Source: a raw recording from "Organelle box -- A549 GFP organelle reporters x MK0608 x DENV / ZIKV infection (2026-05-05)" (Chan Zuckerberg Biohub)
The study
Live A549 human lung adenocarcinoma cells, each well carrying one GFP organelle marker and one mCherry dengue or Zika virus reporter, were imaged with or without infection, in MK-0608 (a blocker of viral genome replication) or its solvent DMSO.

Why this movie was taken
It is one of 16 fields of well G3, an uninfected control with 30 µM MK-0608, to set beside uninfected and Zika-infected wells in DMSO. Top left: GFP-G3BP1, a stress granule marker (maximum projection, perhaps not the cells' whole depth). Top right: label-free phase, one plane. Bottom left: mCherry pAL17, a Zika translocation sensor; from general knowledge, such sensors are anchored in the endoplasmic reticulum and move into the nucleus when cut by viral protease. Bottom right: merge, GFP green, mCherry magenta. Spinning-disk confocal, 0.353 µm per pixel. Only 4 frames, at 0, 6, 12 and 18 h after the first; cells can move, divide or detach unseen between them. Fluorescence is shown at gamma 0.7 with fixed contrast and can saturate; bleaching, drift and focus are uncorrected. Fields may overlap and are not independent replicates. The field was not chosen for what it shows.

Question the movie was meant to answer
Without virus but with the drug, do the distributions of G3BP1 and the sensor, and the cells' shape and number, change over 18 h, and if so how?

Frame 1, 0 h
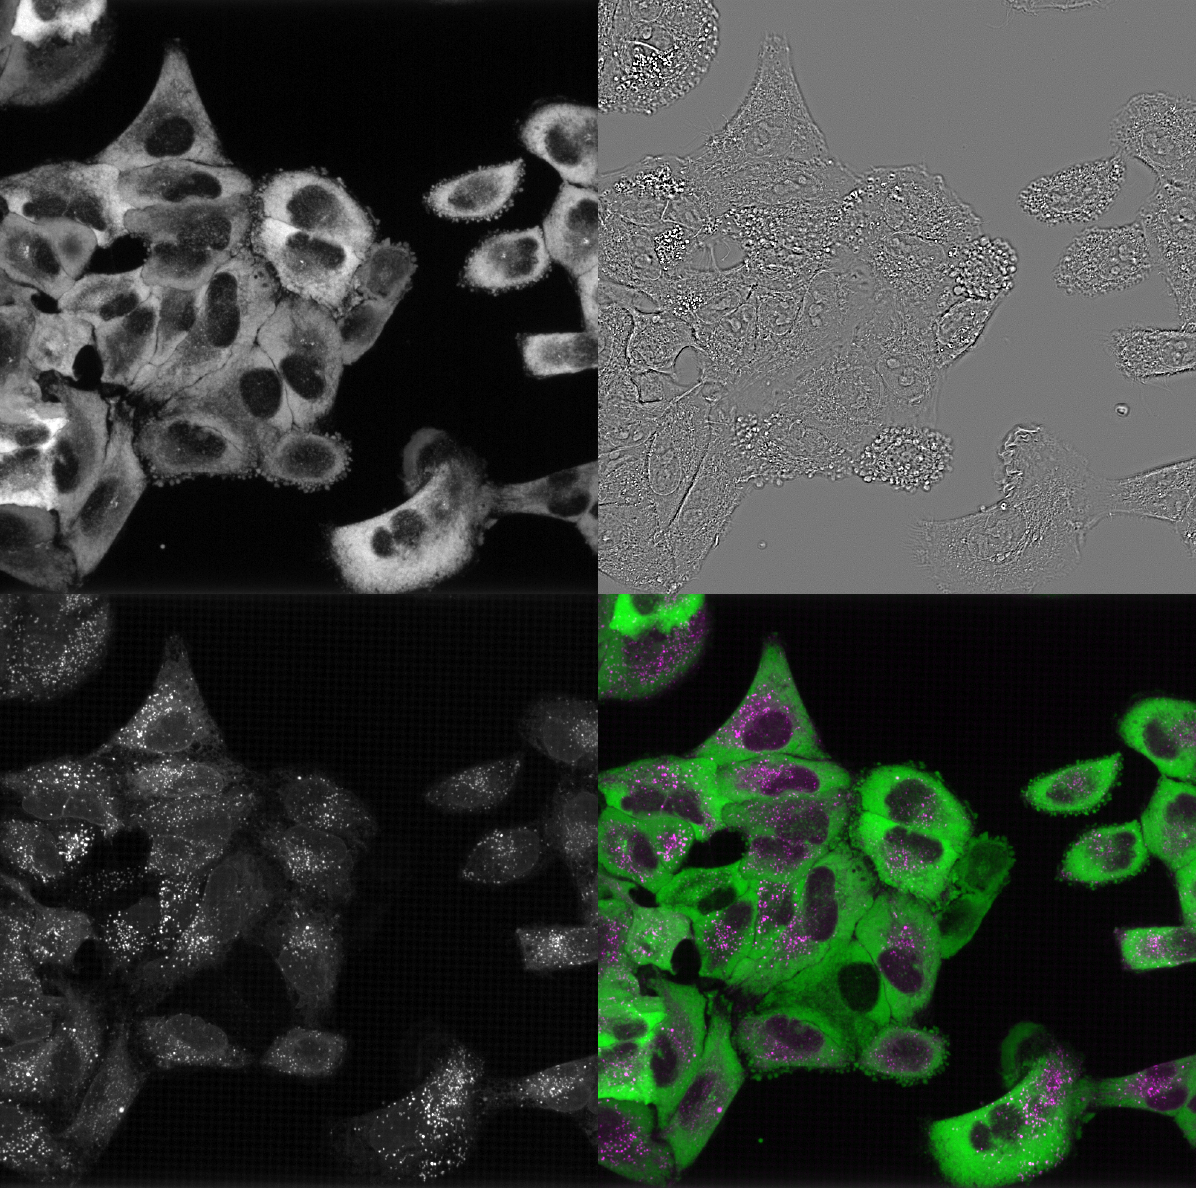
These A549 lung carcinoma cells carry two reporters that respond to different events. G3BP1 is a cytosolic RNA-binding protein; it is known that when stress stalls translation, mRNAs released from ribosomes help it condense into stress granules. The sensor should stay tethered to the ER until Zika's NS2B-NS3 protease cuts it and frees mCherry to enter the nucleus. MK-0608 is a nucleoside analogue that targets the viral polymerase, so with no virus here the field asks whether the drug or the culture conditions alone disturb either reporter or the cells.

At this first time point the cells look largely unstressed by the G3BP1 measure: it fills the cytoplasm smoothly and is mostly kept out of the nuclei, with only a few small specks and no widespread granules. Its level differs between neighbours, probably reflecting uneven expression. The sensor forms many cytoplasmic puncta, often beside the nucleus, over a faint haze, without strong nuclear accumulation, as expected without protease. The puncta could be lysosomal mCherry or aggregates; no marker here tells which.

Most cells adhere in a spread epithelial island, but several at its edge and nearby are compact and fringed with small blebs. That suggests cortical stress or weakened attachment, though one frame cannot show whether they are dying or what caused it.

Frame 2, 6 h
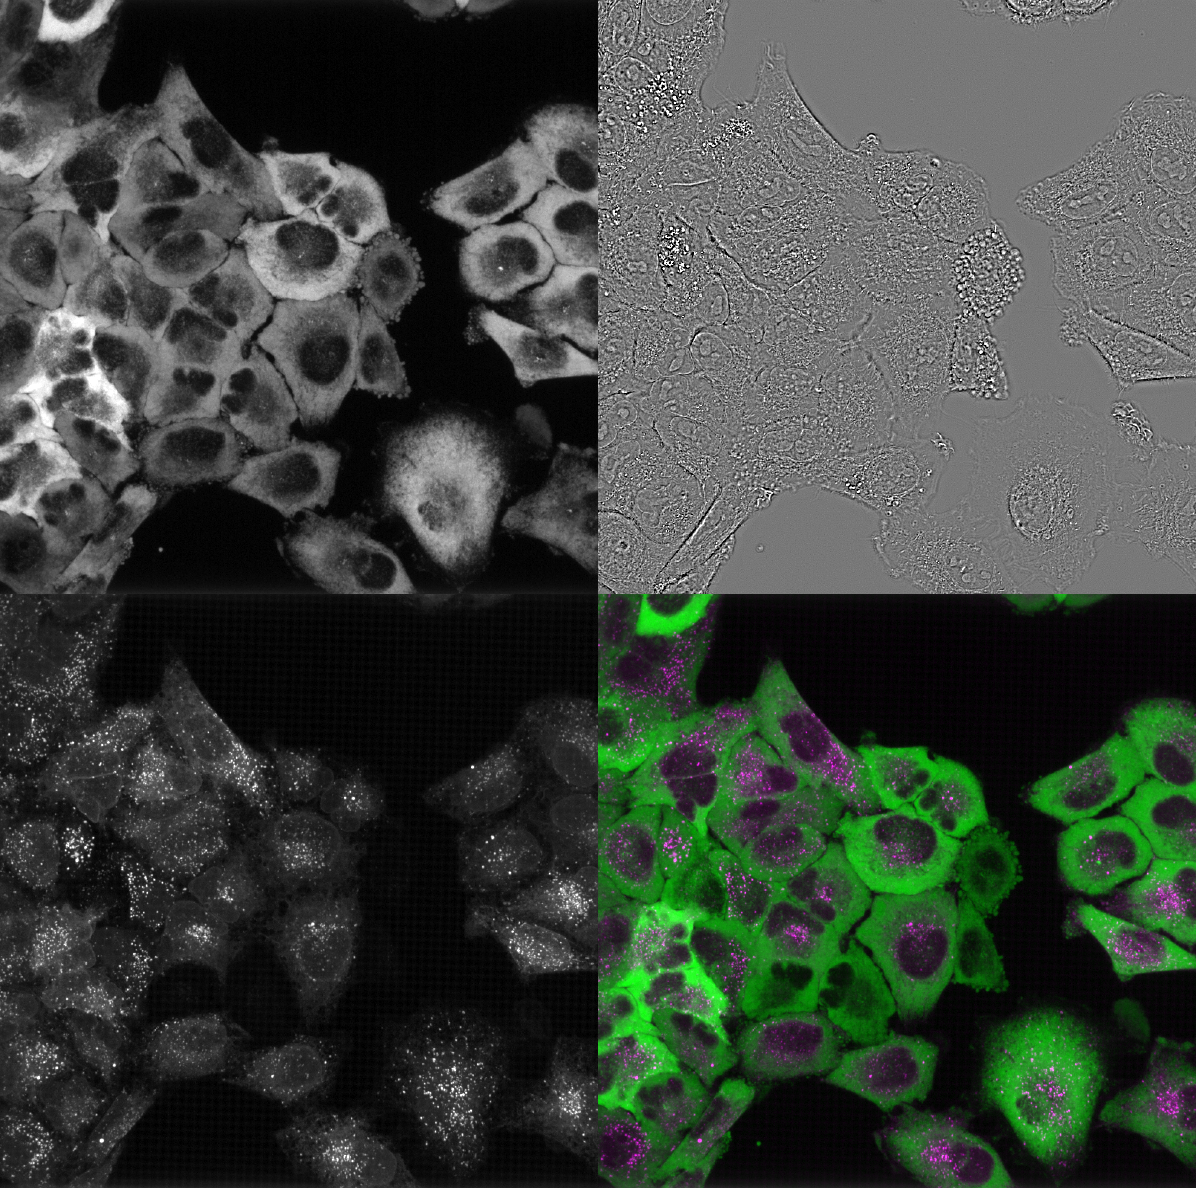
The population is spreading, closing its gaps and probably dividing, rather than deteriorating. Neighbouring cells have closed the holes inside the island. Most of the blebbed cells, including the one at the island's lower margin and the two isolated ones opposite, now have broader bodies and smoother edges, so their cortical disturbance was largely reversible and not a commitment to death. The process is not one-way, though: on the island's outer edge one cell still blebs, and the neighbour just below it, smooth-edged at 0 h, is now covered in blebs too.

Where two bright G3BP1 cells sat together at 0 h, there are now one large cell and two small neighbours with lobed nuclei. A similar small pair lies deeper in the island. These are probably recent daughters whose nuclei are still reshaping after mitosis, though division was not caught and cells may have moved in.

G3BP1 remains diffuse with rare specks, giving no sign of a widespread stress granule response. The sensor stays punctate, gathering near the nucleus in several cells, probably as organelles reposition while cells reshape; no clear nuclear accumulation appears, as expected without viral protease.

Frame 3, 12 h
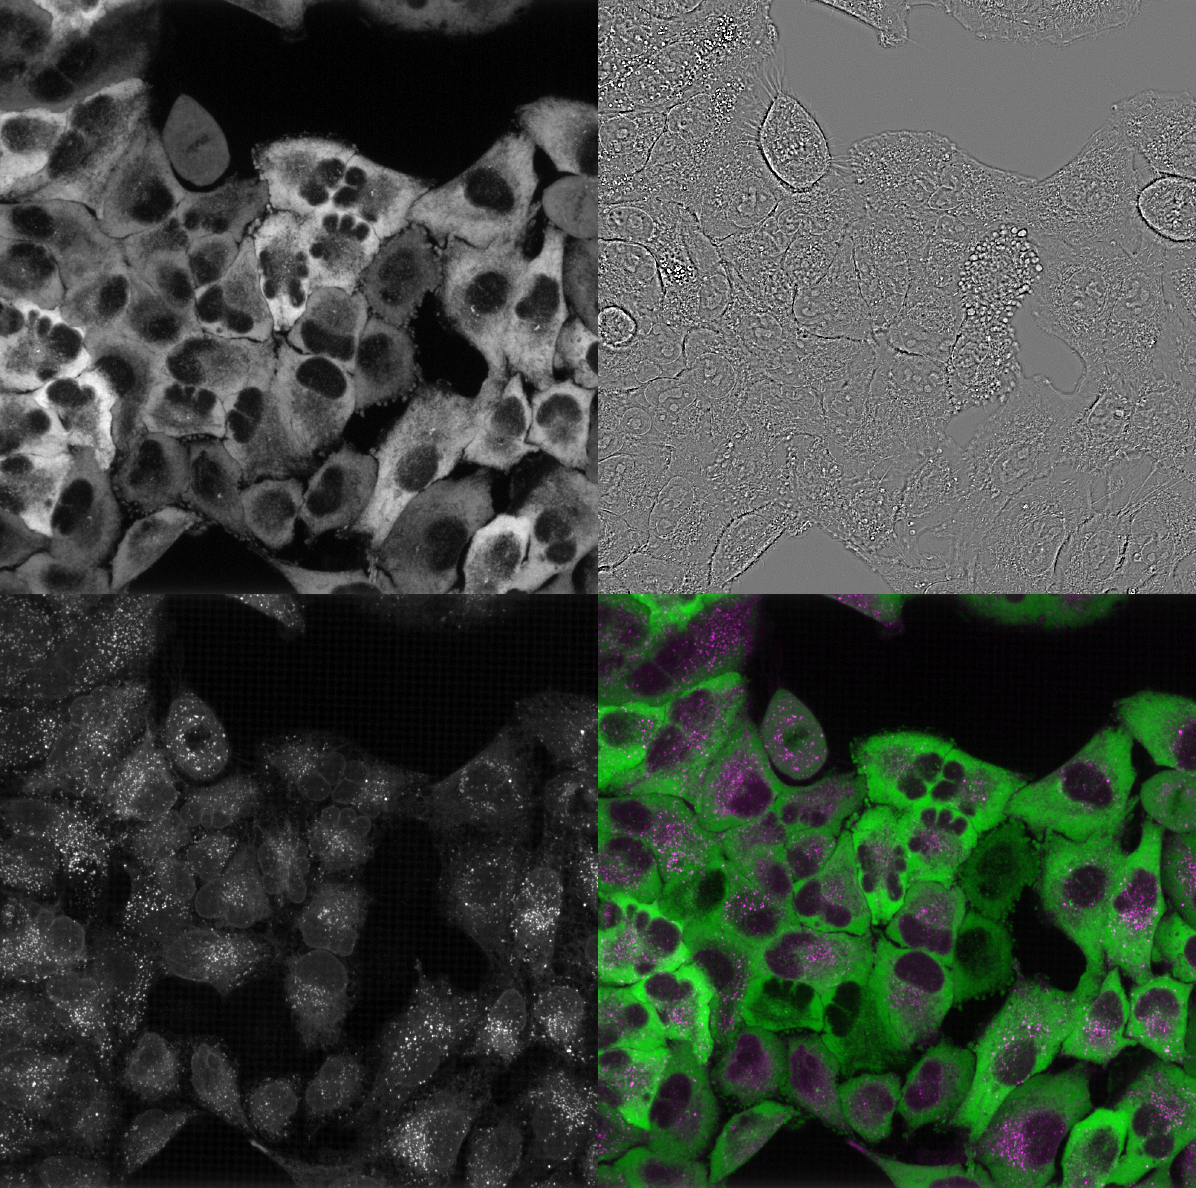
The population is still proliferating and joining up. At the island's upper edge a cell has rounded, held by retraction fibres. G3BP1 fills it except for a thin bar, the condensed chromosomes at a metaphase-like stage after nuclear envelope breakdown. The sensor leaves a wider, rounder clear zone around that bar, and its puncta scatter through the surrounding cytoplasm. This fits ER and other membranes being kept off the spindle, which in other cultured cells lies in a membrane-free exclusion zone (PMC9066052). A second rounded cell in the opposite group has a faint bar and a similar clear zone, so it is very probably mitotic too. The large bright G3BP1 cell and its two small neighbours are now four bright cells, so the large one probably divided unseen. Spreading cells have bridged much of the gap between the groups.

Lobed nuclei persist, including in the pair deeper in the island and in all four bright cells, so my earlier reading of brief post-mitotic reshaping is weakened; lasting lobulation arising as nuclei re-form, or imperfect segregation, is possible. Uninfected DMSO fields contain similarly lobed nuclei, so the drug is not needed for them.

The two blebbing cells still bleb yet stay attached, arguing against rapid death. G3BP1 remains diffuse, and the sensor stays punctate without clear nuclear accumulation, so neither stress granules nor cleavage is evident.

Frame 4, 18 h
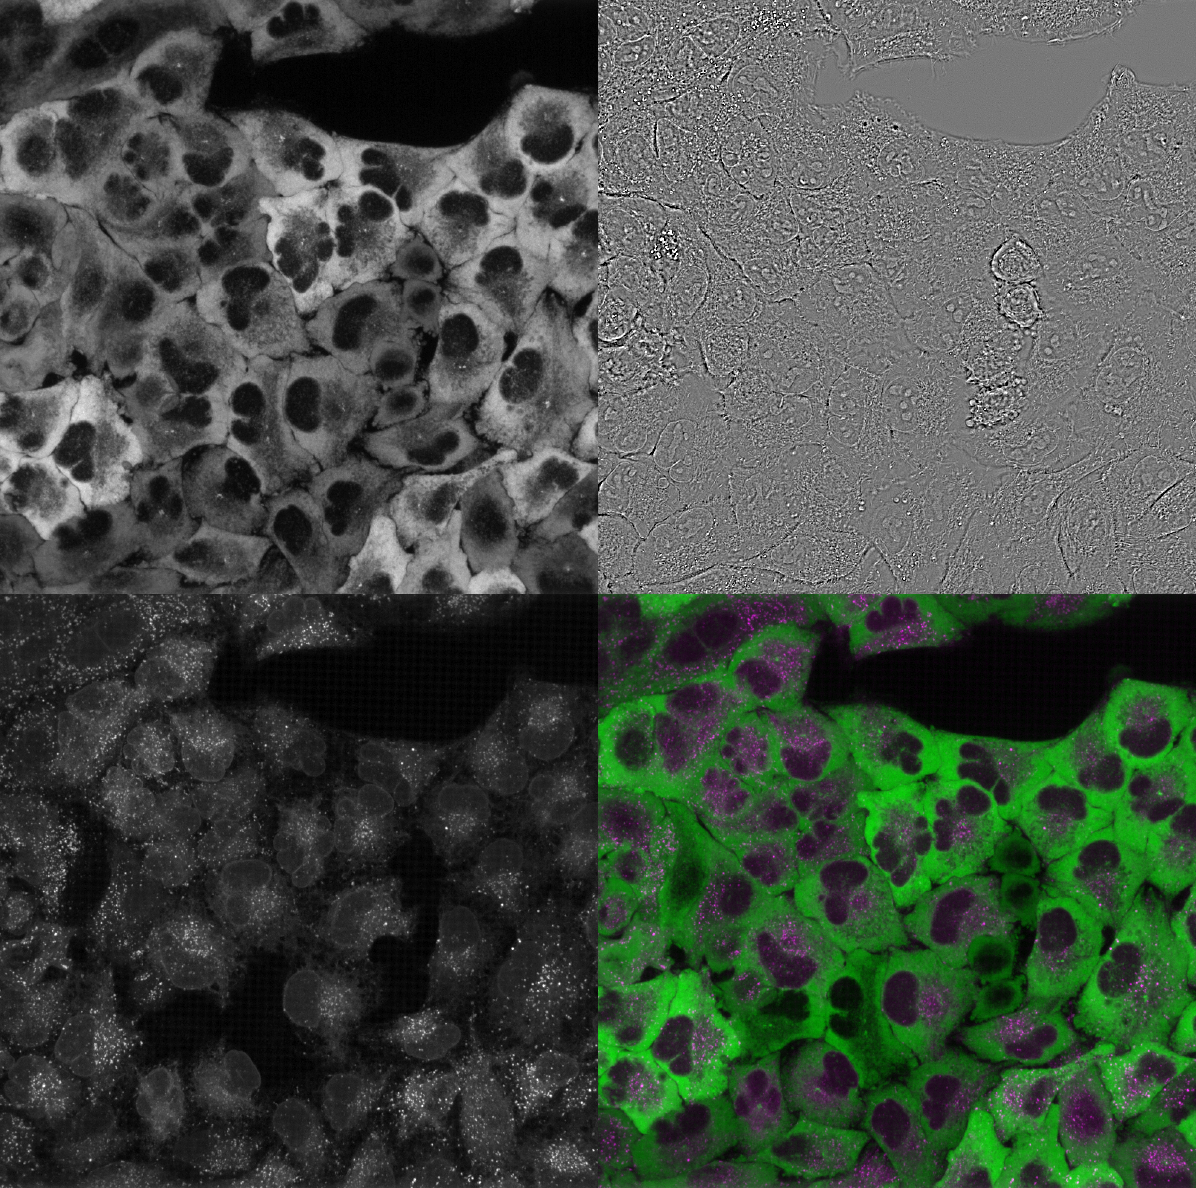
The sheet nears confluence as cells divide and spread: neighbours have closed the gaps between the two groups, leaving one main free margin, and cells now cover about 84% of the field against 73% at 12 h. Where the two blebbing cells stood there are now four small, rounded, nucleated cells, two at each site, all without obvious sensor signal like the originals. Both probably divided unseen, so their blebbing was compatible with proliferation, although the four stay compact and their health is uncertain. A second cluster of compact, rough-surfaced cells lies on the island's far side, where one small rounded cell sat at 12 h; neither reporter tells whether they are dividing or failing. The metaphase-like cell has gone, and two adjacent cells with multilobed nuclei nearby may be its daughters.

Indented or lobed nuclei are now more widespread, including among cells that had mostly oval ones. Crowding, cytoskeletal pulling around the centrosome, or faulty mitosis could explain this. Uninfected DMSO fields have similar nuclei, some already at 0 h, so MK-0608 is not required, though it could still change how often they form.

G3BP1 stays cytoplasmic with sparse specks. The sensor remains punctate with faint nuclear rims, seen since 0 h and fitting ER continuous with the nuclear envelope. Over 18 h neither reporter shows a clear redistribution, whereas cell coverage and nuclear shape change.

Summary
Diffuse cytoplasmic G3BP1 reports cells without widespread stress granules. The sensor's mCherry is expected to stay tethered to the ER unless viral protease frees it to enter nuclei. At 0 h A549 cells formed an island with holes, and several cells were compact and blebbed. By 6 h neighbours had closed the holes and most blebbed cells had spread, so their cortical disturbance was largely reversible, although one smooth edge cell had begun to bleb beside another that persisted. At 12 h metaphase-like cells showed proliferation directly: G3BP1 was excluded only from the chromosome bar, while the sensor left a wider, spindle-like clear zone. By 18 h spreading and probable unseen divisions had brought the sheet near confluence. The two blebbing cells had apparently become four small, compact cells.

G3BP1 stayed diffuse with sparse specks. The sensor stayed punctate, often gathered beside the nucleus, with faint nuclear rims throughout. Its puncta become finer and dimmer by 18 h, but they do so equally in uninfected DMSO fields, so this is not specific to the drug; bleaching or focus could contribute. Lobed or indented nuclei became more common from 6 to 18 h.

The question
The movie answers most of it. At all four times G3BP1 remains cytoplasmic without widespread granules. Sensor signal inside nuclei is roughly 0.9 to 1.0 times that just outside, within the range of three uninfected DMSO fields (about 0.8 to 1.1). In a Zika-infected DMSO field it exceeds 2 by 12 h and G3BP1 forms bright granules by 18 h, so both reporters can switch and here do not. Short-lived granules between frames could have been missed. Cell shape and number do change: blebbed cells spread between 0 and 6 h, coverage rises from about 51% to 84%, apparent cell number rises, and nuclei become more lobed (12 and 18 h). Uninfected DMSO fields also fill in (50 to 73%, 66 to 81% and 53 to 85%), bleb at 0 h and contain lobed nuclei. No change here therefore needs MK-0608. Fields of single wells cannot exclude a modest effect on rates, and migration across the field edges prevents a division rate.

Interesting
1. Nuclei become lobed as the sheet fills, and the probable daughters of the bright G3BP1 cells and of the metaphase-like cell all have lobed nuclei. Lobes may therefore arise as nuclei re-form after mitosis; in other cells, defective reassembly does produce lobulation (PMC4350100). Cytoskeletal pulling, crowding or imaging stress could also contribute, and the four compact daughters have rounder nuclei. The DMSO fields make a drug-only cause unlikely. H2B and lamin imaging every few minutes, with unimaged wells and a dose series, would separate these.

2. Sensor puncta often cluster beside the nucleus, in some cells next to an indentation (18 h), but scatter around the spindle in metaphase-like cells (12 h). Lysosomes or Golgi gathered at the centrosome might share that space, and the puncta may be degraded sensor, since mCherry stays fluorescent in lysosomes (PMC3931630). I am moderately sure of the placement, not the identity. LAMP1, Golgi, ER and pericentrin staining, plus blocked lysosomal degradation, would test this.

3. Two neighbouring edge cells, one blebbing from 0 h and one from 6 h, lacked obvious sensor signal, yet probably divided. They may be a weakly adherent subpopulation, but some sensor-dark neighbours spread normally, so a link is doubtful. In freshly plated human stem cells, dynamic blebbing differs from apoptotic blebbing and hinders attachment (PMC6414319). Faster imaging with annexin V, a caspase reporter and ROCK inhibition would test survival and contractility, while tracking more sensor-dark cells would test the link.

